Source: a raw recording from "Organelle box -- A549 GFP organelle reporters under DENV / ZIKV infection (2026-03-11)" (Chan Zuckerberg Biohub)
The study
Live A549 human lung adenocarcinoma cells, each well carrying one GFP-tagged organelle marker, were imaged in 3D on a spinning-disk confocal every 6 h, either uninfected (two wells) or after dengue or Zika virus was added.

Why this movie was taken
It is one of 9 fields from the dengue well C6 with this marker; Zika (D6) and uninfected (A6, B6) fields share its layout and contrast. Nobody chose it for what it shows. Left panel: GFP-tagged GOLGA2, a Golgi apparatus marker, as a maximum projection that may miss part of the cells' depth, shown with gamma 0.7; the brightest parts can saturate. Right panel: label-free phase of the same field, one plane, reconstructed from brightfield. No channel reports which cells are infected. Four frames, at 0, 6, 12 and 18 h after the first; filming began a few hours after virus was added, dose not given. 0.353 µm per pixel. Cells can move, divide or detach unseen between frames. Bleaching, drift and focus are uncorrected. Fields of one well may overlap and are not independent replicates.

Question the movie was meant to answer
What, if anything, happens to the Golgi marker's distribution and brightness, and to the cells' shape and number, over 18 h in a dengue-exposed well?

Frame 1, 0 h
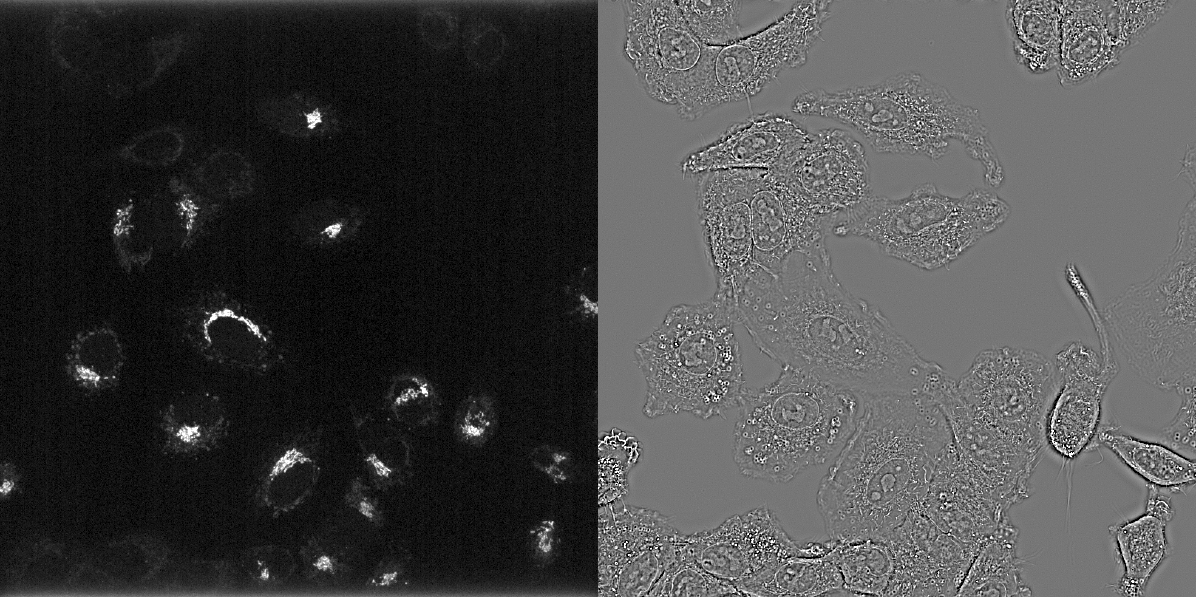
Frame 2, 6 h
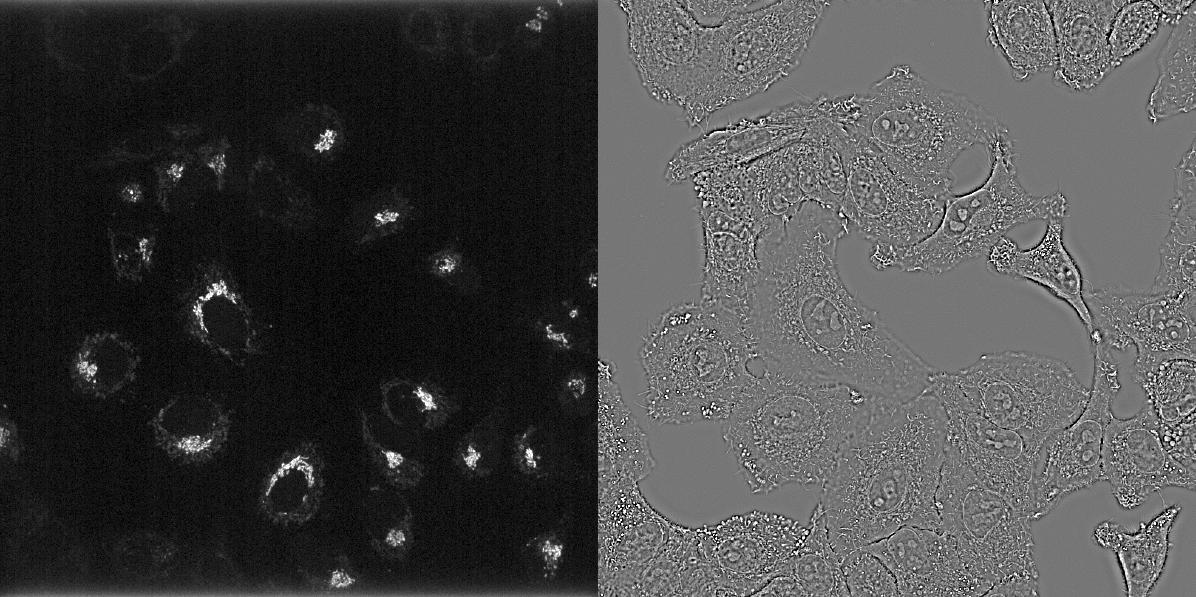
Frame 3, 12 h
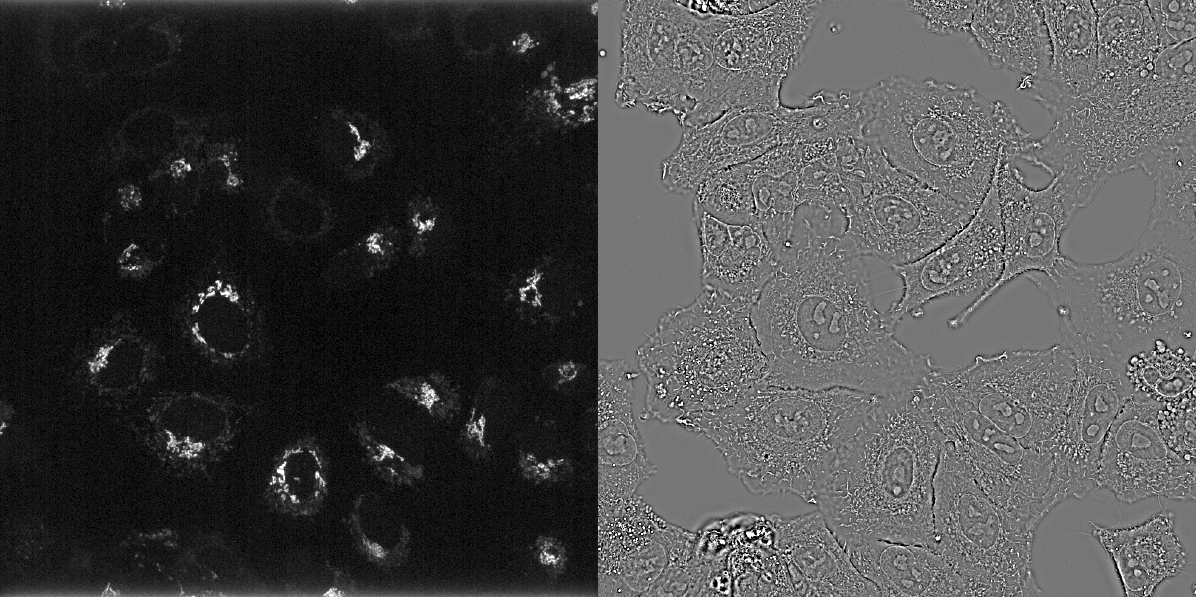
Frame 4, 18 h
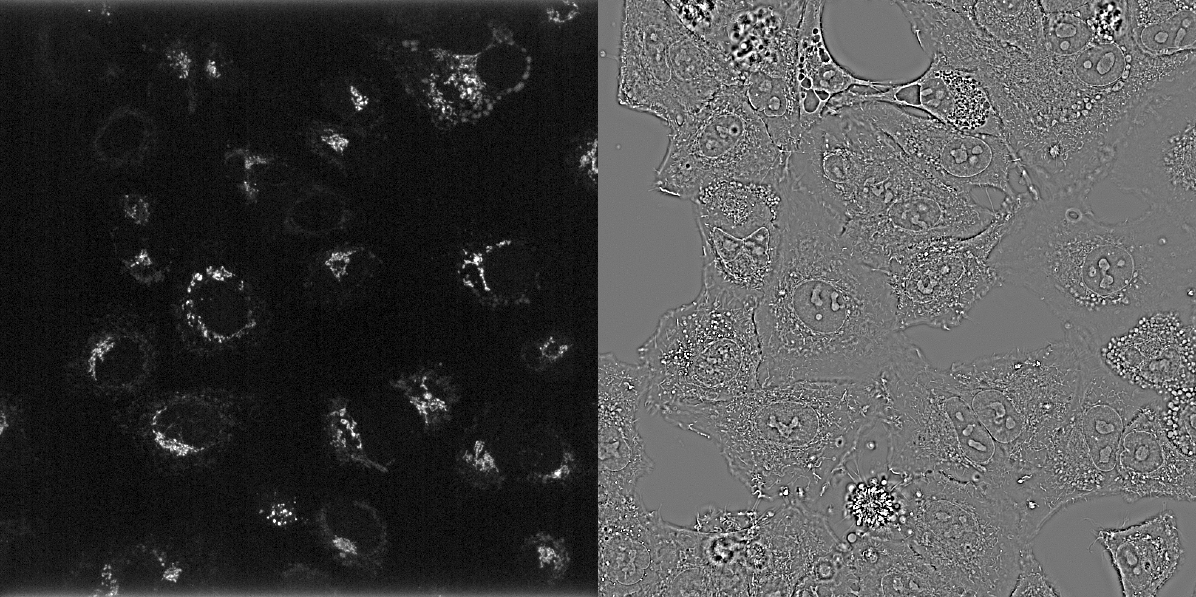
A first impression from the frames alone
Golgi ribbon unlinks into a necklace that stays on the nuclear rim. GM130 goes from one smooth arc on one side of the nucleus (0 h), to a clumpy band (6 h), to separated clumps (12 h), to a beaded, nearly complete ring (18 h). The pieces spread around the nucleus but do not scatter into the broad cytoplasm, as ministacks do when microtubules are lost. That suggests lost lateral links, or loss of a single organizing centre, while perinuclear retention holds. The nuclear void also becomes rounder and probably larger. Ribbon unlinking is a known step in G2, so a prolonged or stalled G2 is an alternative to a dengue effect or to simple flattening. This is one cell without an infection marker.

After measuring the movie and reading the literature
Golgi arc becomes beads around the nucleus
In one undivided cell from a dengue-exposed well, the Golgi apparatus went from one arc to about twenty beads around most of the nucleus in 18 hours; only one other cell in that field did the same, and whether the virus caused it is untested.

The Golgi of most mammalian cells is a ribbon of joined stacks at one side of the nucleus. The first reader saw that ribbon come apart into a necklace in one large flat cell. The pixels agree. The nucleus is recognisable by its nucleoli from 6 to 18 h and compatible at 0 h. GOLGA2 goes from an arc in which one piece holds 96% of the bright area to 20 pieces, none above 21%. The pieces stay mostly within 4 µm of the nuclear rim while the nucleus rounds and perhaps enlarges. The ring is incomplete, 67-81% of the perimeter, and at the strictest threshold occupied perimeter falls; dim beads complete the circle. The cell is not seen to divide.

The necklace is rare: 2 of about 20 measured Golgis in this movie, and none noticed in five other movies. The second cell makes its ring at 12 h; at 18 h a granular body with Golgi dots lies in its place, probably that cell dying.

Loss of Golgi continuity is broader but not universal. At 18 h, 11 of 47 Golgis in two dengue fields, 4 of 16 in a Zika field and 4 of 74 in three uninfected fields have more than three effective pieces. At 12 h the dengue and uninfected fractions do not clearly differ, fragmented Golgis also occur in uninfected fields at 6 and 12 h, and the gap shrinks when granular regions are left out. Focus or debris may contribute, because phase sharpness rises more in exposed fields. With one well per virus and no infection marker, this is a difference between fields, not a shown effect of dengue.

The best reading has two parts. The circumnuclear layout is probably ordinary: in RPE1 cells the Golgi extends along the nuclear equator in S and G2, and one uninfected arc cell here appears to divide within 6 h. The breaking of that layout is more likely virus-associated stress, at about even odds. Dengue and Zika are reported to disperse GM130 at 48 h and Zika at 24 h. A stalled G2 remains the main rival. Cell size alone is less likely, since a nucleus of nearly equal size in the field has a mostly continuous Golgi, but no equal-sized uninfected nucleus was measured.

Loss of lateral links is inferred; loss of an organizing centre is untested. The projection cannot exclude thin connections, and saturation may hide gaps at 0 h. The record has no paper. What remains as new is one live sequence of a known kind. Infection and cell-cycle reporters, with the 3D stack and size-matched controls, would decide it.

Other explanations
1. S/G2 equatorial Golgi, with slow or arrested G2 (about 30% as main cause; likely explains the starting arc). For: RPE1 Golgi spreads along the nuclear equator in S/G2, with a scattering index that also rises; the nucleus rounds; in uninfected B6 one arc cell at 0 h is replaced at 6 h by two rounded cells with speckled Golgi, apparently daughters (1 event). Against: no division of the target in 18 h; that paper places marked fragmentation in prophase. Virus-induced arrest would merge this with the favoured reading. A cell-cycle reporter is needed and absent.

2. Large flat cell (about 10% alone). For: largest nucleus measured (306 µm²), hence a long rim; the field's other large nuclei have less fragmentation but still 0.36-0.44 occupancy. Against: a 288 µm² nucleus in the field has 1.3 effective pieces; the second necklace cell has only a 166 µm² nucleus; 4 uninfected cells have 1.1-1.6 effective pieces and occupancy 0.17-0.53. Their nuclei are 141-196 µm², so the reader's equal-size test was not met.

3. Imaging effect (about 10%). Saturation can merge pieces at 0 h; the projection can hide or falsely join links; dimmer Golgis score more pieces (Spearman -0.25). Phase sharpness rises in dengue (11.9 to 15.5; 14.7 to 17.9) and Zika (12.8 to 15.0) more than in uninfected fields (14.4 to 15.4; 14.7 to 15.8; 13.0 to 12.9), so focus or debris differences are a live confound for the field comparison. Against: gaps are plain in the raw target images and survive three thresholds.

4. Well difference unrelated to virus: cannot be excluded with one well per virus; fields are similar at 0 h.

5. Microtubule loss: less likely because pieces stay near the rim; tubulin not imaged.

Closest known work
Nearest for layout, PMC7290758 (opened): RPE1 Golgi extends along the nuclear equator in S/G2 and largely encircles the nucleus, live and with GM130 staining. Same: one-sided to circumnuclear, held at the rim, interphase. Differs: uninfected, followed to division, described as extended ribbon with marked fragmentation in prophase.

Nearest for virus, PMC8648732 (opened): dengue and Zika (MOI 3, 48 h; Vero, BHK-21, C6/36), or dengue NS1 alone, turn GM130 into a fuzzy dispersed pattern. Same: virus, marker, loss of compact Golgi. Differs: fixed, late, diffuse, other cell lines.

PMC8699624 (opened): Zika-infected SNB19 Golgi changes from one contiguous unit to a more dispersed structure at the viroplasm core and surface at 24 h; Zika S-phase arrest is mentioned. Differs: Zika, fixed, arranged around the viroplasm.

Search abstracts only, not opened: PMC8834581 (Golgi, centrosome and microtubules in the cell cycle), PMC7940470 (SUN1/SUN2-nesprin and Golgi dispersal), PMC3807340 (foot-and-mouth disease virus protease scatters the Golgi).

Left as new: a live 18 h sequence of arc to rim-bound beads in one undivided cell of a dengue-exposed A549 well.

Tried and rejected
Threshold alone as cause of the target's fragmentation: rejected at 70, 100 and 140; saturation at 0 h and focus are not fully excluded.
Cell swap: rejected for 6-18 h by nucleoli; 0 h less certain.
Mitosis of the target at the sampled times: rejected by intact nucleus and nucleoli; unseen intervals are 6 h.
Field comparison: at threshold 140, Zika has 0/5 cells above 3 effective pieces at 18 h and uninfected 5/46 against dengue 8/23; at threshold 70, 9/53 dengue, 4/18 Zika, 1/80 uninfected. At relative threshold 0.3 the 18 h medians differ little: 1.28 and 1.18 dengue, 1.14 Zika, 1.00-1.04 uninfected.
Two Zika cells spread around the nucleus have 1.6-3.2 effective pieces: not counted as necklaces.
Three control crops fell on empty or dim areas and one proved ambiguous between phase and GFP outlines. Size-matched uninfected nuclei not found.
The last literature search was refused.

